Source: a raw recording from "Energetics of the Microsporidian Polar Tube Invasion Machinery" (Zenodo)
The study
The work concerns the energetics of the polar tube, the invasion apparatus of microsporidia. Live spores of Anncaliia algerae are filmed in a polar tube firing (germination) assay in media with 0, 0.5, 1, 2, 3 or 4% methylcellulose, a thickener that raises the viscosity of the medium; 0% is the control.

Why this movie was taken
It is one of many single-spore clips collected so that firing can be compared across viscosities; this is spore 7 at 4%, the highest concentration. There is one greyscale channel of high-speed transmitted light (exact contrast method uncertain), with no fluorescent marker: brightness reflects refraction and focus. Scale 0.1524 µm per pixel; field 39.3 by 55.0 µm; 372 frames, 7.59 ms apart (about 132 per second), 0 to 2.81 s. Even spacing is assumed, because some file timestamps lag and then bunch up. Time 0 is only the clip start; the germination trigger, its timing and the temperature are not given. The authors cropped the clip in space and time around one spore, but other spores and their tubes may be in view. All frames are kept, lightly smoothed, with a contrast curve that boosts faint detail.

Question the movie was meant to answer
In this thick medium, does the spore's polar tube change during the clip, and if so when, how fast, how far and along what path?

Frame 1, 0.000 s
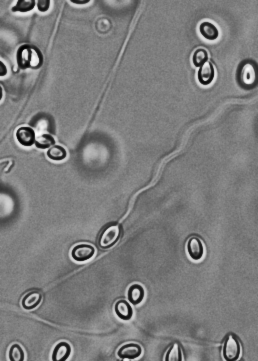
Each *Anncaliia algerae* spore is a walled cell only about 3–4 µm long, built to inject its contents into a host. From other work, an unfired spore holds a polar tube coiled around its sporoplasm, the infectious nucleus and cytoplasm, anchored at the apical end beneath a thin spot in the wall. On germination, rising internal pressure, probably osmotic and aided by the swelling posterior vacuole, is thought to drive the tube out, turning it inside out like a sleeve, and then push the sporoplasm through it. Because the tube grows at its tip, drag outside and flow within both cost energy; 4% methylcellulose raises the external load, testing whether firing slows, shortens or bends.

This population is already mixed. One central spore has an everted tube leaving its pole and running in gentle waves for at least 30 µm, out of view; other thin, straighter tubes cross the field, some from spores outside it or out of focus. Many spores, including the small cluster on the left, show thick refractile walls and no visible tube, so they may be unfired, though a tube out of focus could be missed. A single frame cannot tell whether any tube is still extending or carrying cargo.

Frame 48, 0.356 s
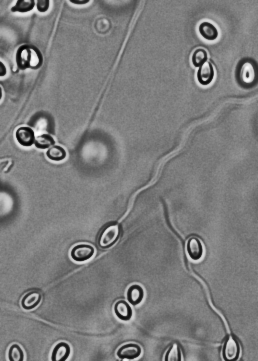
The pointed spore near the edge of the field germinates in this interval, making it probably the intended spore 7. A short stub breaks out at its apical pole at about 0.06 s, probably just after the thin anterior wall gave way. The tube then reaches roughly 4 µm by 0.18 s, 8 µm by 0.24 s and 23 µm by 0.36 s. Its tip therefore speeds up from about 30 to 150 µm/s, so 4% methylcellulose has not stalled it.

The bends persist where they formed while only the tip advances. This fits eversion, with new tube added at the front rather than the shaft sliding through the gel, so outside drag may act mainly near the tip. The acceleration might reflect rising pressure or easier release of coils; the frames cannot separate these. The tube passes a neighbouring spore without visibly displacing it, and may run at a different depth. No cargo is discernible. The older tubes remain unchanged, so they have probably finished extending.

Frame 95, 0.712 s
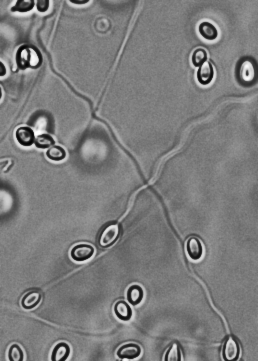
Spore 7's tube is still everting but has passed its fastest phase. The tip runs at close to 200 µm/s from about 0.36 to 0.45 s, then slows to about 130 µm/s near 0.48 s and 100 µm/s near 0.55 s. It creeps on at a few tens of µm/s, and the tube reaches nearly 60 µm in projected length by 0.71 s. Since the gel is presumably uniform, the decline probably reflects falling spore pressure, growing resistance to flow inside the lengthening tube, or tube running out; length alone cannot separate these.

The tube crosses the central spore's tube without moving it, so they may lie at different depths. It bends sharply where it crosses the older straight tube, perhaps from contact, though it also bends elsewhere. Near the upper spores the slowing tip swings through an S-shaped bend toward another older tube. The existing bends stay in place, further supporting growth at the tip.

Inside the spore, the refractile centre begins to dim relative to its rim, while neighbouring spores hardly change. Contents are probably starting to leave for the tube, though a slight tilt could also dim it. No sporoplasm is visible emerging, so delivery of cargo is not shown.

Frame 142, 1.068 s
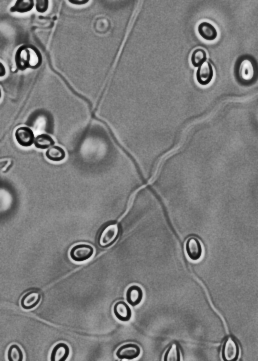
Spore 7's tube has nearly stopped advancing, and its far end is now folding up. From about 0.77 to 0.95 s the last several micrometres, beside the upper spores, shift sideways and deepen into a bend. By 1.07 s they lie as closely stacked, roughly parallel folds next to an older straight tube, while the rest of the shaft keeps its shape. This refines the earlier note: bends stay fixed along the shaft, but not near the tip.

The folding probably means tube is still being pushed forward or everted slowly behind a tip that can hardly move, so the flexible end buckles. The thick medium, contact with the older tube or a surface, or weakening pressure could each stall the tip. The folded path looks a few micrometres longer, suggesting slow residual extension, but overlap and defocus make that uncertain. Relaxation of an already finished tube is an alternative. No sporoplasm is distinguishable at the tip.

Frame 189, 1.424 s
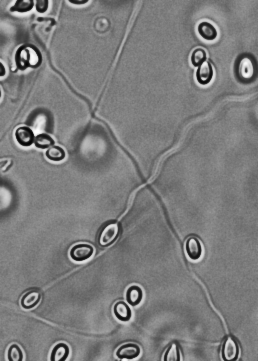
Spore 7's tube has almost stopped lengthening, but the system is not idle. From the spore to the upper spores, its shaft keeps the same path and bends, so any remaining eversion is far below the earlier burst of nearly 200 µm/s.

At the folded far end, the pale stacked folds give way to a darker hook. Its end grows out of the corner beside the older tube and works about 2 µm back toward spore 7's own shaft, at several µm/s. This is probably a little more tube being everted at a turned-back tip under residual pressure; elastic relaxation, or a tilt that brings existing folds into focus, could give part of it.

Meanwhile the centre of the spore goes on darkening relative to its bright rim, while the outline keeps its width and neighbouring spores hardly change. That probably means contents are passing into the tube while it looks static; a tilt of this one spore is the alternative. In other microsporidia the tube likewise pauses at full length while sporoplasm passes through it (PMC10931468). No swelling travels along the shaft and no droplet appears at the tip, so cargo transfer remains undemonstrated. The older tubes stay still.

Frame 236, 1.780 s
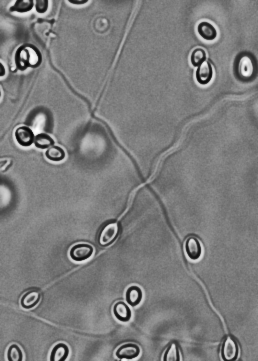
Spore 7's tube is probably still being fed out very slowly at its far end. Beside the upper spores, the compact curl opens into a hook: its near-transverse part stays in place while the free end works gradually back toward the tube's own shaft. It ends about 1 to 2 µm farther along in projection, a few µm/s at most, against nearly 200 µm/s at the peak.

This gradual, one-way movement favours weak residual pressure still everting tube at a tip that had turned back on itself. Elastic uncurling, or a tilt bringing existing tube into focus, could give the same displacement, so added length is not proven.

The rest of the shaft holds its bends, consistent with change confined to the distal end. The spore's centre keeps dimming, which fits continued loss of contents into the tube. The small irregular tip could be a fold seen end-on, and no expanding sporoplasm droplet is recognisable. The older tubes remain still.

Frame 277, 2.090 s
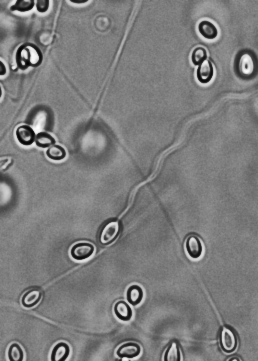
Spore 7 now appears to deliver its cargo. A rounded body begins to swell beside the distal hook at about 1.91 s, some 1.85 s after the tube first emerged, and becomes a smooth sphere a little under 2 µm wide by about 2.05 s. It is probably the emerging sporoplasm, although no nucleus is resolved.

From about 1.97 to 2.04 s the whole tube becomes thinner, fainter and nearly straight, and its distal folds fade from view, either drawn out or emptied. The spore swings into line with the tube and is drawn about 0.9 µm toward it by 2.04 s and 1.3 to 1.4 µm by 2.09 s. Defocus could dim the tube but would not pull the spore. Because the waves vanish while the spore also moves closer, the shaft has probably lost about 3 µm, roughly half as slack and half by towing. Loss of the contents that distended it would let an elastic wall recoil. In another microsporidian, tubes also shorten after cargo emerges, and empty tubes are narrower than filled ones (PMC10931468).

The sharp bend at the older tube disappears, so contact was not holding it firmly. By comparison, the thin, straight older tubes may be emptied, whereas the central spore's wide, wavy tube may still be filled.

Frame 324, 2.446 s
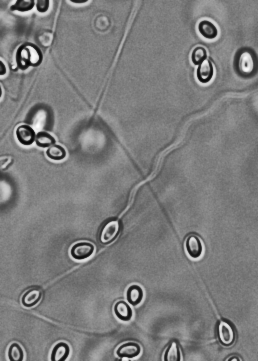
Spore 7's emptied tube is still shortening, but in a slow, fading phase. It draws the spore about another 1 µm along its own axis, first at roughly 4–5 µm/s and later nearer 2 µm/s, compared with about 15–20 µm/s during the abrupt recoil. Neighbouring spores stay put, so the spore is being pulled by its tube, not carried by flow.

The decelerating creep fits an elastic tube wall relaxing against viscous drag on the spore, which 4% methylcellulose would increase; slow drainage of remaining contents could give the same course. The far end barely moves, so it is probably held by the gel, a surface or the crowded structures there.

The presumed sporoplasm stays attached or close to the tube end at about 2 µm across, with no clear growth. Its internal contrast shifts slightly, perhaps through settling or focus. Most visible delivery therefore seems complete, although the sphere's identity remains inferred.

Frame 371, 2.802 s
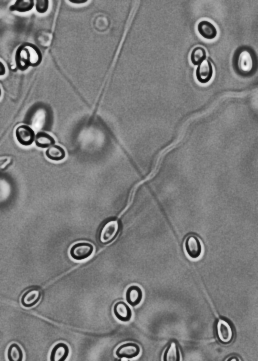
Spore 7's emptied tube has almost finished shortening. The spore moves only about 0.4 µm farther along its tube, after allowing for a slight drift shared by all spores, so the pull averages roughly 1 µm/s, compared with about 2 µm/s late in the previous interval. This continued decay fits a recoiling elastic wall using up its tension against viscous drag.

The distal shaft near the presumed sporoplasm now bows slightly instead of running straight. That probably means the tension there is low, though local gel movement could also bend so thin a tube. The sphere stays at the tube end, about 2 µm across and without clear growth, so no further delivery is visible; its release from the tube is not shown either.

Spore 7 therefore fired, extended and apparently delivered cargo within the clip despite 4% methylcellulose. One spore's clip cannot say how much the gel slowed each step.

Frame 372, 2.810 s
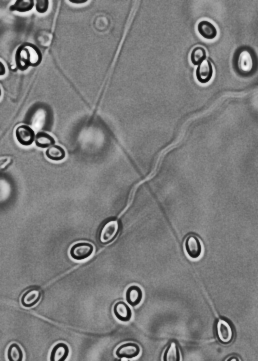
Spore 7's system shows no visible change over this single 7.6 ms frame. At the last measured pull of about 1 µm/s, the spore would move less than 0.01 µm, too little to resolve, so the stillness cannot show whether the emptied tube has fully relaxed or is still creeping. It does exclude another burst of eversion at nearly 200 µm/s, which would have moved the tip by about 1.5 µm. A second recoil at 15–20 µm/s would have moved the spore only 0.1 to 0.15 µm, near the limit of what could be seen.

The presumed sporoplasm remains at the distal end, next to the tube. The central spore's wide, wavy tube also keeps its width and bends, as it has throughout the clip. If that tube is still filled, it has not discharged and recoiled as spore 7's did, though a stable, already emptied tube cannot be ruled out. The clip therefore ends with spore 7's tube extended, apparently emptied and nearly relaxed, with the fate of its cargo unresolved.

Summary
A microsporidian spore infects by turning a coiled tube inside out and passing its sporoplasm through it, probably driven by internal pressure. Spore 7 germinated at about 0.06 s. Its tip accelerated from roughly 30 to nearly 200 µm/s between 0.36 and 0.45 s, then slowed, reaching nearly 60 µm by 0.71 s. Bends along the shaft stayed where they formed, consistent with new tube being added at the tip. From about 0.77 to 1.07 s the distal end folded, probably because tube was still being fed into a nearly stalled tip, and its end then crept on until about 1.8 s. Meanwhile the spore's centre darkened steadily, probably as contents left it. From 1.91 s a sphere, presumably the sporoplasm, swelled beside that end to about 2 µm. By 2.09 s the tube had thinned, straightened and pulled the spore 1.3–1.4 µm, at 15–20 µm/s during the recoil. The pull then faded to about 1 µm/s by 2.80 s, as expected of an elastic wall relaxing against drag.

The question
Yes, the tube changes, and the movie answers clearly when and along what path, and well in projection how fast and how far. The spore has no new tube at 0.000 s. By 0.712 s its tube passes a neighbouring spore, crosses the central spore's tube, bends at an older straight tube and reaches the upper spores. The frames between give the peak speed of nearly 200 µm/s. The folded end at 1.780 s and the straight, thin tube at 2.446 and 2.810 s show the later changes. True length and any movement in depth are unmeasured, and folding hides the final length. How far methylcellulose altered the firing is not settled. One 0% spore from the dataset reached a similar 150–200 µm/s, also made a wavy tube with a curled end, paused and then released a body, so none of these features requires the gel; two spores cannot measure a modest effect.

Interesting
1. Cargo appeared abruptly, more than a second after rapid extension ended, yet the spore dimmed throughout the pause. Sporoplasm may be moving through a tube that looks static, as in the static phase described for other firings (PMC10381864, PMC10931468). A folded tip need not be the block: a 0% spore with an open coil also took about 2 s from firing to release. The delay is clear if the sphere is sporoplasm; the flow is probable, because tilt could also dim the spore. Labelling nuclei and membrane would time the passage.

2. The tube lost its waves as it narrowed and towed its spore. Contents may hold the wall distended, storing elastic energy released on emptying. The recoil is certain and its cause probable. Measuring tube width and spore speed across viscosities, with laser cutting before and after discharge, would test this.

3. The central spore's wide, wavy tube never changed, whereas spore 7's became thin and straight on apparent emptying. The central spore already had a dark centre like spore 7's just before release, so it might be an arrested delivery with cargo still in the tube. Confidence is low, because its far end is out of view and it could be empty. Nuclear staining and longer, wider recordings would tell.

